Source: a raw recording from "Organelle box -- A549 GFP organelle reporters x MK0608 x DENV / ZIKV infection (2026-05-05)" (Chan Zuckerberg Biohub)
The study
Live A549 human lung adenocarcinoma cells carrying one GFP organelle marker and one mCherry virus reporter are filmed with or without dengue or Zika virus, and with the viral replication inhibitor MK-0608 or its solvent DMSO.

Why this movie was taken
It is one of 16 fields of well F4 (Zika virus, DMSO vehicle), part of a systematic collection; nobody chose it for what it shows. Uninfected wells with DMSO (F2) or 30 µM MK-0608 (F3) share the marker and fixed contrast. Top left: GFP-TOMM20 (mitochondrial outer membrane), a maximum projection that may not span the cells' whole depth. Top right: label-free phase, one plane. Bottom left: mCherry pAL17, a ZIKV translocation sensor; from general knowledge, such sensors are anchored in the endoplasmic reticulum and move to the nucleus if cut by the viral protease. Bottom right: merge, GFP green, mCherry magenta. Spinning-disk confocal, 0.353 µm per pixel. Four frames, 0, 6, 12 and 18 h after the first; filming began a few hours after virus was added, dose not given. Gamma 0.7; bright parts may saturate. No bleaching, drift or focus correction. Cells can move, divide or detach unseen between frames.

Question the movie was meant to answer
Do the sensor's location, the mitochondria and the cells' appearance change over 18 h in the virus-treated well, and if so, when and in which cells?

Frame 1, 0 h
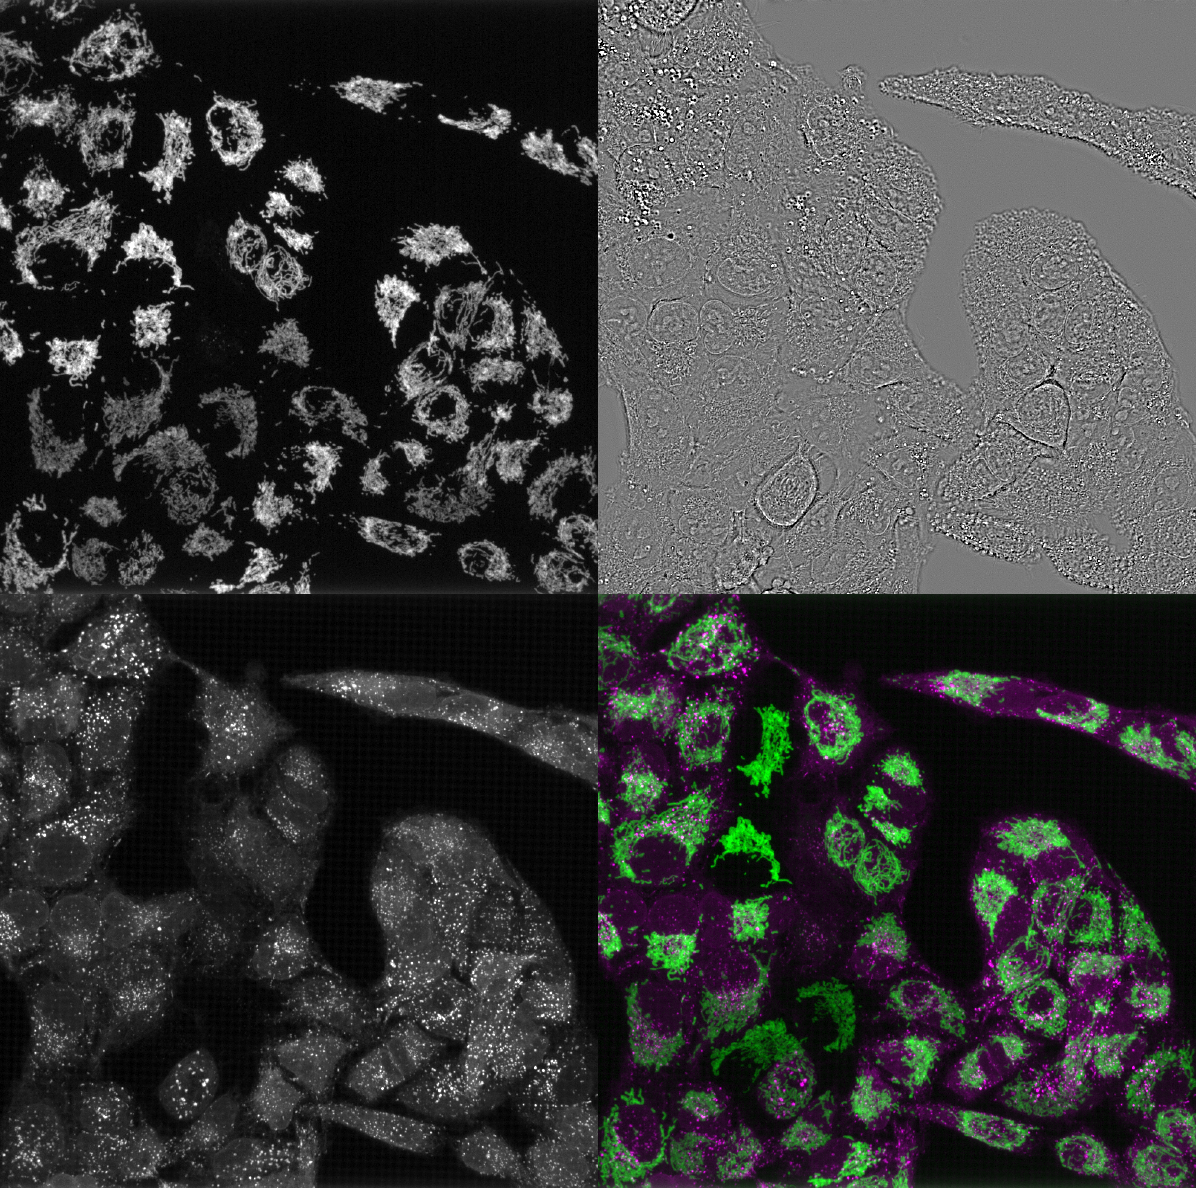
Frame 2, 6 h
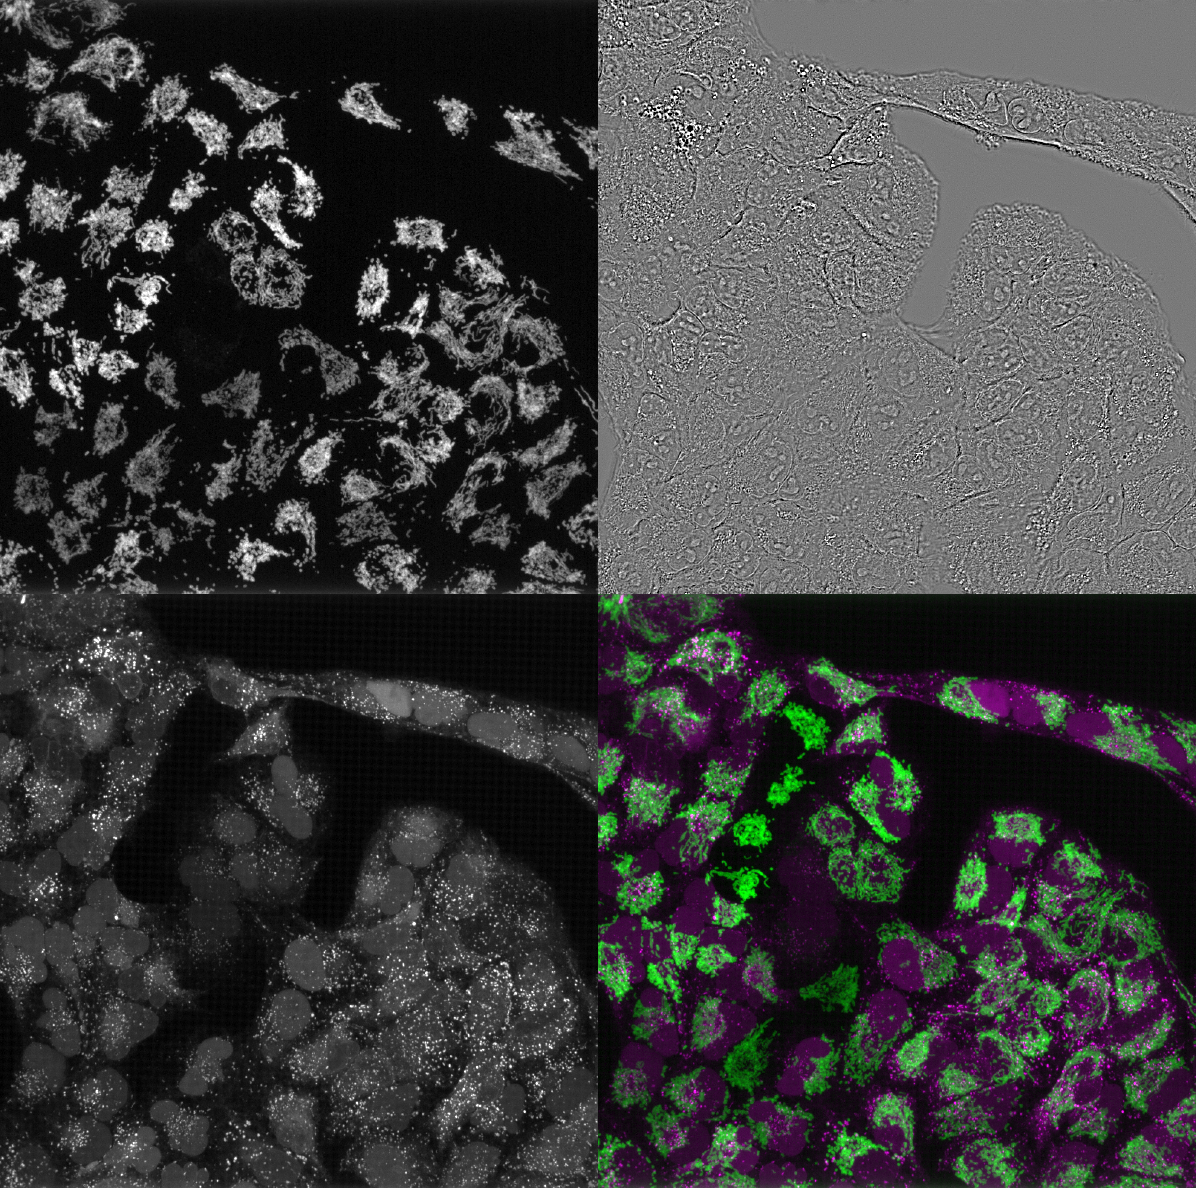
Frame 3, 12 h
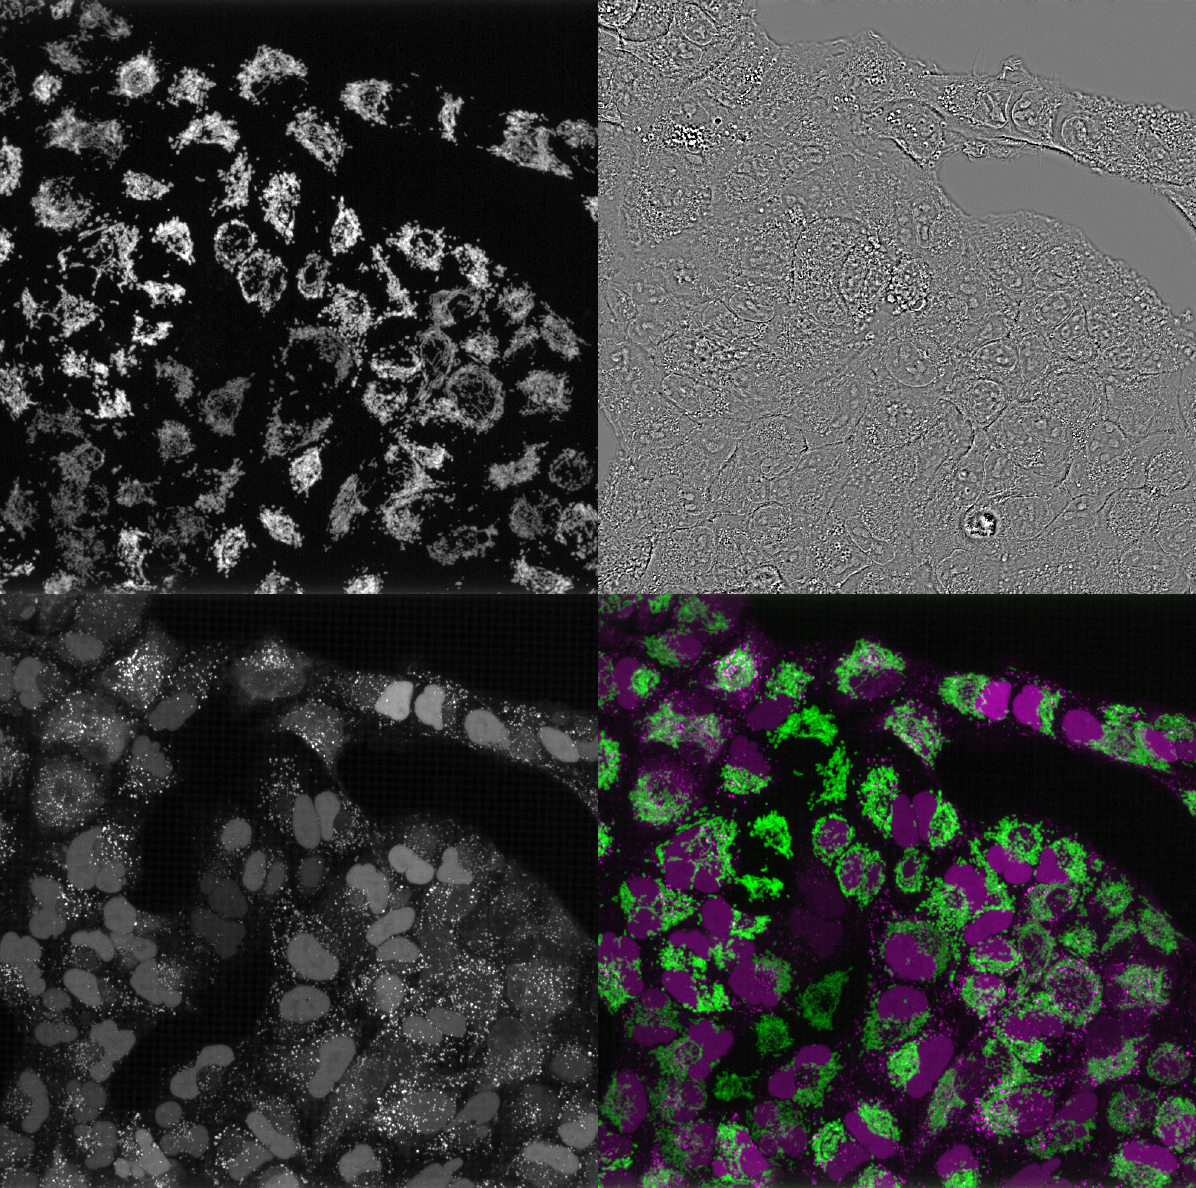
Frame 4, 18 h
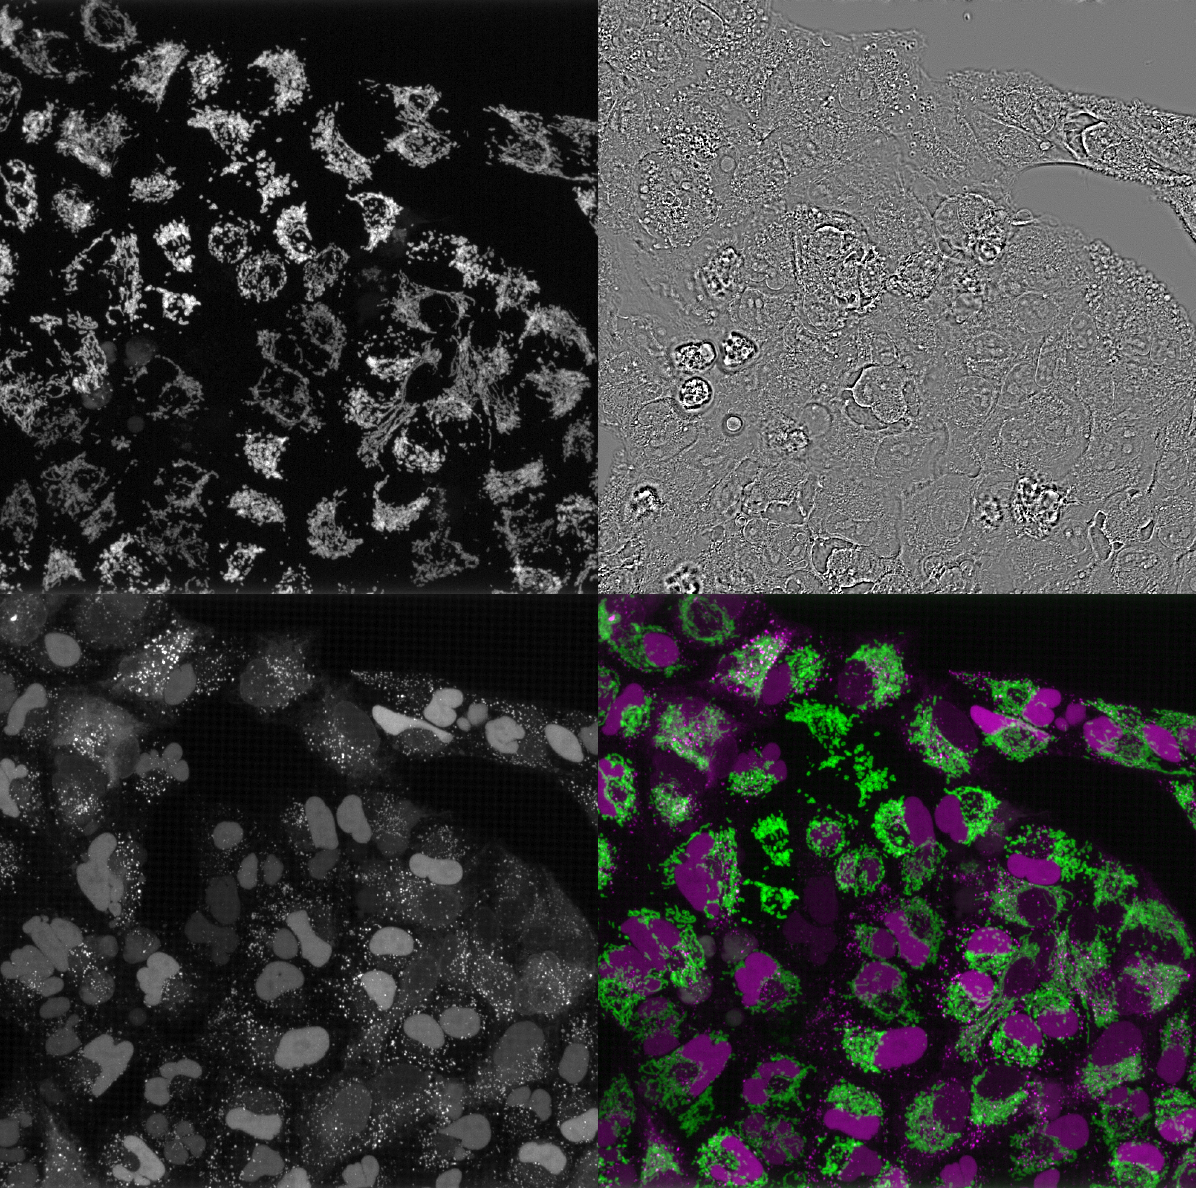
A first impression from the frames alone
Notched nuclei cup a rounded, mitochondria-poor zone beside the nucleus. Frames: nuclei filled with cleaved sensor are kidney-shaped or lobed from 6 h. By 18 h several face a rounded zone with faint residual sensor, with mitochondria massed around it and sparse inside. Established: Zika replication compartments converge beside the nucleus in other cells, and factories exclude mitochondria in one glioblastoma line. Inference: the zone is a consolidated viral ER compartment that indents the nucleus and displaces mitochondria. If so, nuclear shape plus the mitochondrial void could mark replication stage in living cells without a viral stain. Some notches are already present at 6 h, so they may come before a large compartment, or come from abnormal division or normal A549 nuclear shape.

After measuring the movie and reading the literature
Zika-treated cells: bean-shaped nuclei beside a rounded zone
In Zika-treated lung cells whose infection sensor has fired, many nuclei become bean-shaped and many have a rounded patch of leftover sensor beside them, resembling a virus-built compartment already described in stained cells, but only 11 of 28 such patches were clearly poor in mitochondria.

Three limits come first. The zones are not mitochondria-poor as a class: 28 zones marked from the sensor alone had median mitochondrial cover 0.46 inside and 0.40 around (p=0.87). The rate in uninfected cells could not be measured, since uncleaved sensor does not outline nuclei, and an automatic void search found no Zika excess. No infected MK-0608 arm or viral stain exists for this marker, so cause is untested.

What is seen is this. In Zika-treated A549 cells whose sensor has been cleaved, many nuclei are notched or bean-shaped, and many face a rounded patch keeping faint sensor after the remaining cytoplasm has darkened. Notches deeper than 1.5 um occur in 20 of 37 outlined nuclei in the main field at 18 h, and in 9 of 21 and 13 of 23 in two other fields of the same well; merged nuclei inflate these counts, and no rise with time was shown. At 18 h, 21 of 33 cleaner notches point toward the mitochondrial mass (chance one third), but one field was weak (6 of 13), 12 h was mixed, and the geometry favours this result.

Mitochondria behave variably. Eleven of 28 zones had less than half the cover of their ring, seven almost none; ten had more than their ring. The average profile from the notch shows no void. The maximum projection could hide voids beneath mitochondria, and incomplete depth could leave some mitochondria unsampled. Of twelve low zones traced back, eight could be judged: six sites held mitochondria earlier and were cleared later, but the notch came first in only two. Six-hour gaps make identity an inference.

Three uninfected fields showed no equivalent by eye.

The best explanation is the known Zika viroplasm, about 70% likely. PMC8699624 reports that Zika compacts the ER into a toroidal or spherical compartment beside a concave, bean-like nucleus, mature in 23% of infected cells at 12 h and 79% at 24 h. One-sided clustering of replication vesicles is reported in A549 itself, where West Nile infection makes mitochondria condense onto the cluster rather than leave it. An ordinary Golgi/centrosome recess remains a rival, and may seed the compartment; abnormal division explains some lobed nuclei. What is left as new is small: live A549 with mixed, sometimes progressive, mitochondrial clearing. A mitochondrial void is not supported as a replication-stage marker. ER, dsRNA or NS3, Golgi and centrosome labels, in three dimensions, would decide.

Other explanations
(a) Ordinary Golgi/centrosome recess with endosomal puncta: at 6 h the recess is full of puncta and mitochondria. About 15% as the whole explanation; also fits as the seed of a viroplasm (centrosome in 95% of mature viroplasms). Needs Golgi/centrosome labels; not available. (b) Abnormal division, multinucleation or dying cells: multilobed clusters (near main 155,168 and 178,550) and rounded, apparently dying cells exist; explains some notches but not a single hazy zone. About 10% as main cause. (c) Detection bias, about 5% as the whole effect: cleaved sensor outlines infected nuclei only, so control notches are under-seen; not excluded, as no control nuclei could be segmented. (d) Projection or segmentation: merged nuclei inflate notch counts, and a maximum projection can hide a void under overlying mitochondria or make a thin recess look filled. It cannot create a void from mitochondria that were sampled, but the projection may omit part of the cell depth, so an apparently empty zone could hold unsampled mitochondria.

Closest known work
Nearest: PMC8699624 (opened; part of the Results read): Zika in SNB19 astrocytoma cells; ER condenses into a toroidal or spherical viroplasm and 'the nucleus is typically distorted into a concave bean-like shape adjacent to the viroplasm'. Same: cupped nucleus, rounded juxtanuclear compartment, similar timing. Differs: cell line, ER and viral stains; keyword search found mitochondria only in a reference title. Left as new: live A549 with a mitochondrial label, and mixed mitochondrial behaviour. PMC13288479 (opened, passages): Zika and West Nile replication vesicles cluster on one side of the nucleus in A549 with a vimentin cage; in West Nile infection most mitochondria condense and colocalise with the cluster by 30 h, which differs from exclusion; keyword search found no nuclear-shape result. PMC13517270 (opened, passages): NS3 alone builds a similar juxtanuclear compartment. PMC9640912 (opened, passages): live cleavage reporter with perinuclear ER expansion in dengue. PMC8435300 (not opened, abstract): Zika factories in glioblastoma cells. PMC3447744 (not opened, abstract): kidney-shaped nucleus around the cytomegalovirus assembly compartment.

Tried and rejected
Two earlier nuclear segmentations outlined puncta-rich cytoplasm; not used. A check returned nothing. Solidity in uninfected fields (n=8-10 outlines) is not nuclear shape; discarded. The enclosed-void search rose in uninfected fields too (F2_4 21 to 51, F2_15 31 to 57, F3_8 20 to 57; Zika main 23 to 44, F4_1 22 to 18, F4_14 21 to 30) and caught nuclei and gaps between cells, so it gives no Zika excess and, taken at face value, counts against a Zika-specific void. A general void was rejected. My earlier idea that indentation precedes clearing was tested in a check and not supported.

